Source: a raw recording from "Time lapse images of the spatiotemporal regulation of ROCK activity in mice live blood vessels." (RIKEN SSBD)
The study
Subcutaneous arterioles of living mice were imaged by two-photon microscopy before and after focal laser ablation. Mice carried FRET sensors for ROCK, ERK or PKA, or a calcium sensor in smooth muscle; some received drugs or PBS.

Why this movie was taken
It is one of several control-group recordings with the ROCK (Rho kinase) sensor, for comparison with treated mice. One optical plane, field 145 x 36 µm, 0.284 µm/pixel. Top: total sensor fluorescence (grey; structure, not activity). Bottom: FRET/CFP ratio relative to its baseline median, blue 0.8 through green 1.05 to red 1.3 (higher = more ROCK activity), dim where signal is weak, grey where a detector saturated. 37 frames, 5.01 s apart, 0-183 s. Frames 1-10 are baseline; 11-12 are black (no images). Ablation is inferred to fall in this pause; imaging resumes at frame 13 (62 s). The saved target, presumably the ablation site, is 55% across and 29% down. The sensor is not specific to smooth muscle; ratios are uncalibrated, unreliable in burned tissue and flowing blood, and sensitive to focus. Channel identities are inferred. No motion or focus correction.

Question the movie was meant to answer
Do ROCK sensor ratio and vessel shape change after focal laser ablation, and if so where and when?

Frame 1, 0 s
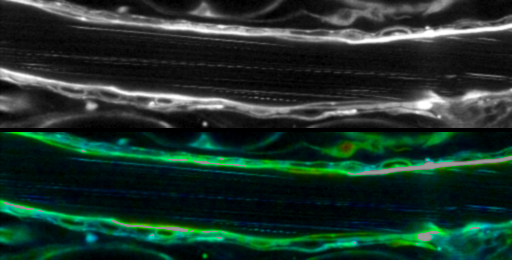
This is a living subcutaneous arteriole cut lengthwise, with a lumen about 17-19 µm wide between two thin walls, narrowing to about 14-16 µm beyond the target. In arterioles generally, an endothelial lining faces the blood and circumferential smooth muscle sets the diameter. Calcium activates myosin light-chain kinase, while RhoA-activated ROCK restrains myosin phosphatase, so force is held at a given calcium level (PMC5322222). ROCK also acts in endothelium, and this sensor is not restricted to muscle, so the bright luminal band may combine both cell types. The dark ovals within the wall are probably nuclei that exclude the sensor, and the large thin-rimmed profiles outside are probably adipocytes.

The experiment will injure a small spot, presumably on the upper wall just right of mid-length, and ask whether ROCK activity and vessel shape change, locally or along the wall.

For now the vessel is uninjured, open and perfused: fine streaks along the lumen are best explained by moving blood elements caught by successive scan lines. Their common slant, even where the walls curve the other way, suggests that blood runs from the wider end toward the narrower one. Wall ratios lie mostly near or slightly below baseline, somewhat higher along the luminal band, especially on the lower wall upstream of the target, without a hotspot at the target itself. One perivascular cell reads high, but mainly in its dim interior, where weak signal makes the ratio unreliable. Saturation hides ROCK activity along much of the upper wall beyond the target.

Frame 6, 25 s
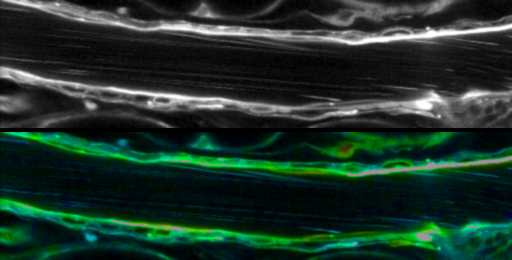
The arteriole holds a steady baseline over these 25 s. Its lumen stays about as wide, so the wall muscle shows neither visible constriction nor relaxation, probably because contractile force and blood pressure remain balanced. ROCK ratios along both walls rise and fall slightly between frames without a lasting, spreading or target-centred increase. The perivascular cell above the wall stays high throughout, so its signal is a pre-existing state rather than an injury response.

Blood keeps flowing, as each frame catches a new set of luminal streaks. The broader, continuous streak beside the lower wall at 15 s is probably a larger or slower element in the marginal stream; it has gone by the next frame, so it did not visibly stick. Small ripples in the upper wall come and go, more consistent with pulse or tissue motion during scanning than with contraction. This short-term variability is what any later response must exceed.

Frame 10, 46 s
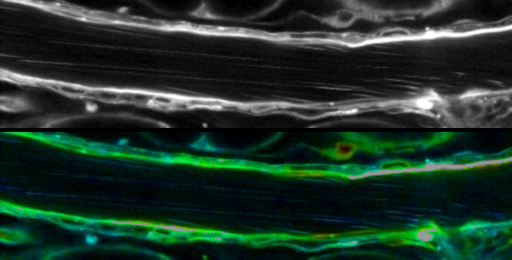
The arteriole reaches the end of its recorded baseline still perfused and at a stable calibre. The small inward bend of the upper wall just beyond the planned injury has been there since the start, so it is resting anatomy and not local constriction. Wall ratios creep up by about 1.5% over these 46 s, but perivascular tissue rises by about 1% as well, so a slow field-wide drift explains this better than ROCK activation. The slightly higher luminal stretches beside the target and on the lower wall predate this interval. Muscle and endothelium therefore show no local or spreading ROCK response before ablation.

The perivascular cell keeps its highest ratio in a dim, sensor-poor interior, enclosed by a brighter rim near 1.05. That interior could be a nucleus or vacuole, where autofluorescence can distort the ratio, so it is not good evidence of high ROCK activity. A small bright spot below the vessel almost vanishes at 25 s and returns from 30 s, a brief focus or tissue shift that sets the scale for small apparent changes.

Changing luminal streaks, some close to the lower wall, show that blood is still flowing.

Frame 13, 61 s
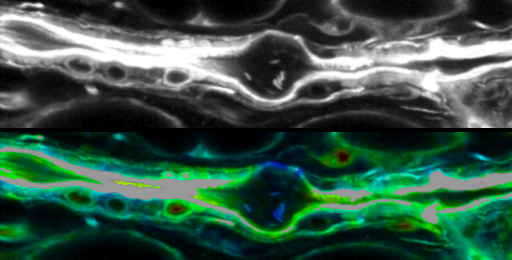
The arteriole has constricted powerfully on both sides of the injury during the unrecorded pause, while the injured segment has not. Its lumen is pinched almost shut upstream and downstream, leaving a pocket about 18 µm wide at the target, matching the original calibre there, so this segment probably failed to contract rather than ballooned. Burned muscle there may be dead or uncoupled; beyond it, released signals or depolarisation probably raised muscle calcium within seconds.

The flanking walls have thickened and their lower-wall nuclei look rounder, as expected when circumferential muscle shortens and the lining crowds inward. Just beyond the pocket, a swollen dark profile now lies beneath the lower lining, where only a thin, flat one was visible before; it may be a shortened or swollen wall cell. Long streaks have given way to short, slanted objects in the pocket, probably platelets or other blood cells moving slowly because flow is nearly blocked.

ROCK's part is unresolved: crowded sensor saturates much of the inner wall, visible outer muscle stays near or below baseline, and only luminal edges beside the pocket read modestly higher. The low ratio at the burned upper wall is unreliable.

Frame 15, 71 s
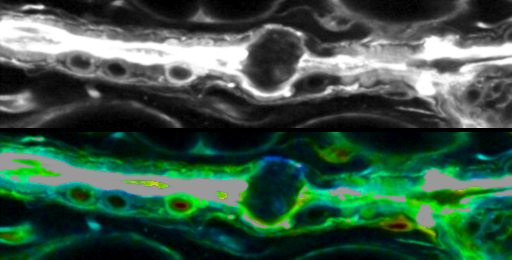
The flanking muscle keeps shortening for several seconds after imaging resumes, fastest between 61 and 66 s. The tapered mouths of the pocket close to blunt ends, and the lumen farther upstream, still open at 61 s, largely collapses by 71 s. Downstream, only narrow gaps remain toward the far end. The injured segment stays about 18-19 µm wide, so its failure to constrict persists. Inner wall, probably crowded endothelium, seems to plug the narrowed lumen.

Short slanted objects remain in the pocket at 66 s, then give way to a faint haze; the blood there is probably nearly trapped, with cells drifting out of plane. A small bright bulge grows on the lower wall beside the pocket, perhaps a blebbing or compressed cell.

ROCK ratio rises modestly at the pocket's lower downstream edge. It also rises in a spindle-shaped outer-wall cell farther downstream: the highest values lie in its dim interior and are unreliable, but the brighter tissue around it climbs too, from about 1.05 to 1.10, although tissue movement could contribute. Saturation conceals most of the contracted inner wall, so ROCK cannot yet be credited with driving closure.

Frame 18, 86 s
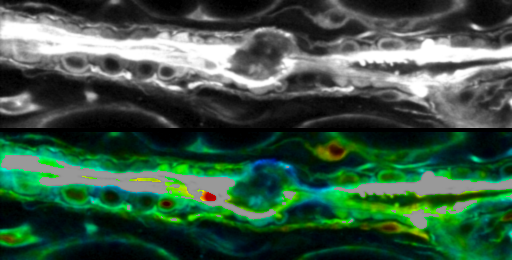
The injured pocket now begins to shrink too, its height falling from roughly 18 to 14 µm, mostly by 81 s, while the flanks stay tightly constricted. Its uninjured lower wall may be contracting, or neighbouring muscle may be drawing it in. The pocket slides upstream by 3-4 µm and the nearest wall nuclei by 2-3 µm past nearly still adipocytes, so the vessel itself is being pulled. Bright material persists low in the pocket from 76 s, probably trapped blood cells or an early clot. Below it, the bulge becomes a ring beside a second, broader swelling, suggesting blebbing or buckling of compressed cells. By 86 s the inner plug just upstream starts to fray into strands.

Downstream, a dark lumen only 1-3 µm wide, edged with fine teeth that are probably folded endothelium, appears as round muscle profiles sharpen. The section has probably shifted toward the midline, so this need not be relaxation.

ROCK ratio rises modestly along this stretch's lower inner wall but falls just downstream of the burn, perhaps from spreading damage. A sharp hotspot appears upstream of the pocket at 76 s, but in a dimmer spot amid saturation, so it is weak evidence for ROCK activation. The perivascular cell's bright rim also rises, from about 1.04 at 61 s to 1.10 at 81 s, so tissue outside the muscle may respond as well.

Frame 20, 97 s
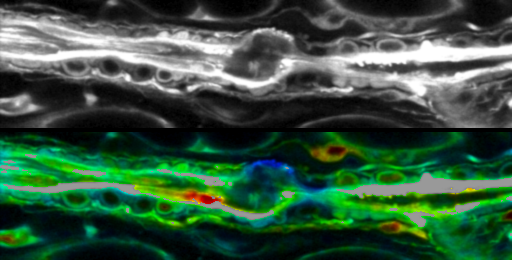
The upstream arteriole stays contracted, but its packed inner core keeps separating: the lengthwise strands first seen near the pocket at 86 s become clear there at 92 s and reach the far upstream end by 97 s. The outer wall barely moves and the muscle nuclei stay rounded, so the muscle has not clearly relaxed. The strands are probably folded endothelium around a slit-like lumen, seen after slight loosening or a small focus shift; re-entering blood could add streaks.

As saturation recedes, the exposed core reads near to moderately above baseline. The hotspot just upstream of the pocket now stretches about 12 µm along the lower core in measurable tissue, strengthening the case for a local ROCK rise, though unmasking, motion and blood remain alternatives.

The pocket holds at about 14 µm, so its shrinkage has paused, while haze occupies its upper part and bright material persists below, perhaps debris or early clot. Its downstream neck stays closed with a low ratio; beyond it, the toothed lumen has begun to widen very slightly, from about 2 to 3 µm.

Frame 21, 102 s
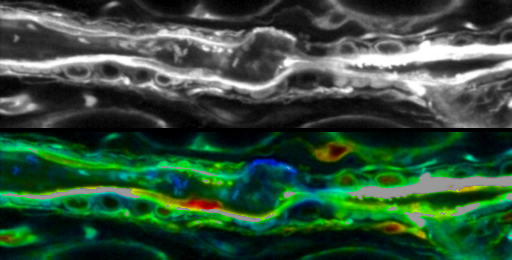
The upstream arteriole has reopened within 5 s: the strands packing its core give way to a dark lumen about 11 µm wide at the far end, only about 4 µm midway, and now continuous with the pocket. The lining moves most, while the lower muscle nuclei are pushed outward by only about 0.6-1 µm and stay rounded. Perivascular landmarks shift by 0.5 µm or less, so a large focus shift is unlikely. Blood pressure has probably pushed the folded lining apart, with the muscle just beginning to yield. The muscle remains partly contracted, since calibre is still well below baseline.

Short, separate particles inside, clustered near the pocket, are probably platelets: they are only 1-3 µm long, and in mice with a ubiquitous fluorescent reporter, platelets and leukocytes shine while red cells hardly do (PMC8037568). Their compact shapes, instead of long streaks, suggest slow flow; the downstream neck stays closed, making this side a near dead end.

The ROCK hotspot remains on the lower inner wall just upstream of the pocket while luminal particles read low, so blood is a less likely source. It is probably in endothelium or inner muscle, though adjacent saturation limits confidence. A high ratio persisting as the lumen opens does not simply track constriction.

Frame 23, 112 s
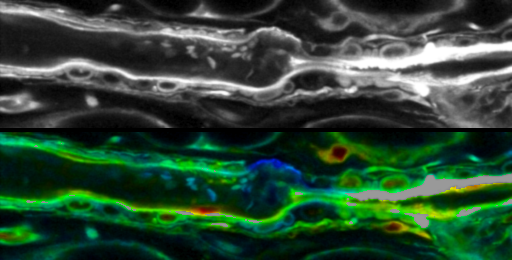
The upstream arteriole keeps widening, and its wall is now lengthening around the lumen, so muscle relaxation is better supported than at 102 s, when mainly the lining had parted. The lower wall moves outward and thins, its rounded nuclei flatten, and the narrow midway stretch opens from about 4 to 8-10 µm, fastest between 102 and 107 s. Calibre is still well below baseline. Blood pressure probably stretches muscle whose calcium or ROCK-sustained force is falling.

The injured pocket stays near 14 µm and the downstream neck remains closed. The pocket drifts back about 1 µm, as if the upstream pull were easing. Beyond the neck, the toothed lumen widens slowly from about 3-4 to 4-5 µm, so the downstream side may be loosening too, without the sudden opening seen upstream. Short particles gather and shift near the pocket while the far lumen clears, consistent with slow flow in a dead end.

As saturation recedes, the lower inner wall reads near to moderately above baseline. The ROCK hotspot narrows to a thin line at the luminal edge, favouring endothelium or inner muscle. Its persistence during dilation means that this local ratio does not track calibre, although thinning or motion could contribute.

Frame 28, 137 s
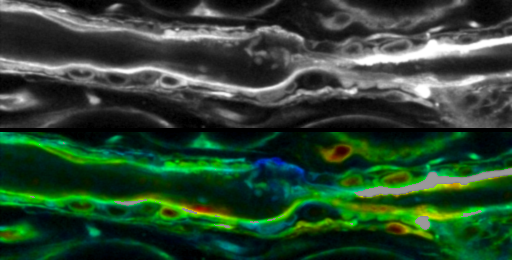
The arteriole keeps reopening beyond the injury: the downstream lumen continues its slow widening, from about 5 µm at 112 s to 6-7 µm, and from 132 s a dark cleft reaches back toward the pocket as the bright neck plug fades. The lining is probably parting there as it did upstream, though a fully open channel is not visible.

Platelet-sized particles clear from the far upstream lumen first and gather in the pocket by 132 s. This supports flow toward the wound, probably through slight leakage at the neck. The clump left under the burn at 137 s may be early platelet aggregation, or merely trapped cells.

Midway upstream, a short stretch of lower wall bulges back inward from 117-122 s, narrowing the lumen there from about 11 to 8 µm beside rounder nuclei. A faint second contour appears above it, so a fold entering the plane or a small focus shift competes with renewed contraction. Elsewhere the upstream lumen holds its width, so the vessel as a whole is not reconstricting.

The ROCK hotspot persists well above its surroundings. Ratios along the downstream lower wall stay modestly raised as it opens, but perivascular tissue has also risen by a few percent, so only part of that rise can be local.

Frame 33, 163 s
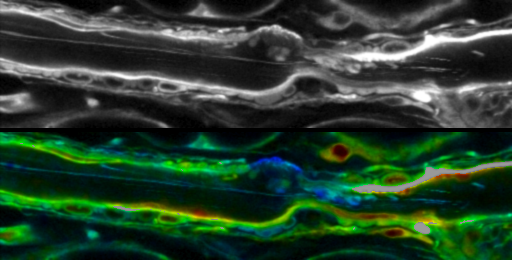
The arteriole has restored flow past the injury. The downstream lumen first widens faster than before, from about 6-7 to 12 µm, mostly as its upper wall moves outward. Packed blood elements, probably largely platelets given their 1-3 µm size, enter the neck from the pocket at 147 s and reach its downstream mouth by 158 s. By 163 s much of this train has cleared, leaving material against the upper neck, and long streaks upstream, clear from 152 s, continue as streaks beyond the neck, indicating faster flow. Muscle relaxation and blood pressure probably opened the neck together. Upstream, the inward bulge flattens again, so at most it was a brief recontraction.

A rounded clump stays under the burn while other cells wash away, making adhesion, probably an early platelet plug, likelier than simple trapping.

ROCK ratio stays raised along the lower wall and increases at the downstream upper wall's luminal edge by 147 s, by more than the few-percent drift in perivascular tissue, though saturation adjoins it. These signals accompany reopening, so high ROCK activity, if real, is not sufficient to keep the vessel closed.

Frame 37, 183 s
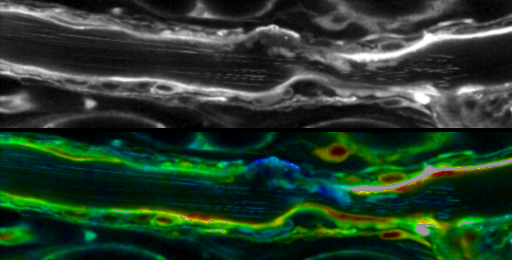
The arteriole ends the recording perfused and still dilating in places, with material clinging to the wound. Many short, parallel streaks run from upstream, through the injured segment and beyond the neck, so flow continues. Widening slows downstream, reaching 13-14 µm against 15-17 µm at baseline; upstream, where much of the lumen still gains 2-3 µm, it reaches about 10-14 µm against 17-19 µm. Midway upstream, both walls bow inward at 173-178 s, narrowing the lumen by about 2 µm, then partly part again as nuclei flatten at 183 s; this could be fluctuating muscle tone, pulse or focus.

The rounded clump under the burn flattens after 173 s, while the compact mass left at the upper neck still protrudes, leaving a channel of roughly 4 µm. A rounded body appears just downstream at 178 s and is gone by 183 s. Early platelet aggregate is probably being reshaped and shed by flow.

ROCK ratio stays high on the lower wall, partly along the stretch that was already highest at rest, and is strong at the downstream upper luminal edge, beside saturation. Perivascular tissue ends only about 3-6% above its start, so these local rises are larger than the drift. The signal therefore outlasts the strongest constriction, but the recording cannot show that ROCK caused it or which cells carry it.

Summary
An arteriole's calibre reflects smooth-muscle force against blood pressure; calcium starts contraction, and ROCK can sustain it by restraining myosin phosphatase (PMC5322222). From 0 to 46 s this vessel was perfused and stable, about 17-19 µm wide and 14-16 µm downstream. By 61 s, after the unrecorded pause, both flanks had constricted almost shut while the injured segment stayed open at about 18 µm, probably because burned muscle could not contract. The flanks tightened until about 71 s, and the pocket shrank to about 14 µm by 86 s. The upstream core frayed into strands from 86 s and became a dark lumen by 102 s; the muscle layer then moved outward and its nuclei flattened, suggesting pressure reopened it as muscle partly relaxed. The downstream lumen opened more gradually, from about 2 µm at 92 s to 4-5 µm at 112 s and 6-7 µm at 137 s, then faster to 12 µm by 163 s. Packed, probably platelet-rich elements passed through the neck from 147 s, and streaming flow spanned the injury by 163 s. At 183 s the upstream lumen was about 10-14 µm wide and the downstream lumen 13-14 µm, while probable platelet aggregate left a channel of roughly 4 µm at the neck.

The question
Partly answered. Vessel shape clearly changes: flanking constriction at 61-71 s, sudden upstream reopening at 97-107 s, gradual downstream recovery from about 97 s that accelerates at 142-163 s, and incomplete dilation at 183 s. ROCK sensor ratio probably rises locally: modestly beside the pocket at 61 s, then as a hotspot just upstream from 76 s, measurable on the lower inner wall from 97 s and lasting to 183 s, and later along both downstream luminal edges. The bright rim of a perivascular cell also rises between 61 and 102 s. Against this, perivascular tissue across the field drifts up by about 3-6%, starting before ablation, and part of the upstream lower wall was already the highest at rest; only the larger rises stand clear of that. The low ratio at the burn is unreliable. Saturation hides most of the inner wall during constriction, and motion, focus and cell crowding could alter ratios. The movie therefore cannot establish ROCK's onset, cell type or causal role; ablation timing is inferred, and this is one vessel.

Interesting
1. The injured segment stays open while both neighbours clamp shut (61-71 s). Local muscle death or uncoupling could spare it; the sparing is clear here, the cause is moderately likely. Two other control recordings show only a small gap or a wedge at the wound, the wedge filling within about 5 s, so its extent varies. Simultaneous calcium imaging and a cell-death dye could test this.

2. ROCK ratio remains high on inner walls as the lumen reopens (102-183 s). It may report endothelial stretch or shear, or muscle ROCK whose force is offset by falling calcium. Raised inner-wall ratios during recovery also occur in another control, strongest on the side that stays narrow. Confidence in the dissociation is moderate, in either mechanism low. Cell-specific ROCK sensors, calcium imaging and a ROCK inhibitor, with less saturated detection, could distinguish them.

3. A dark profile under the lower inner wall, just downstream of the pocket, replaces a thin, flat one during the pause, grows slightly to 66 s, then keeps about the same size and still lifts the lining into the lumen at 183 s. It could be a swollen or rounded wall cell, fluid beneath the endothelium or buckled wall. The hump is clear, its identity uncertain. Z-stacks with endothelial and muscle membrane labels, plus a plasma tracer, would discriminate.

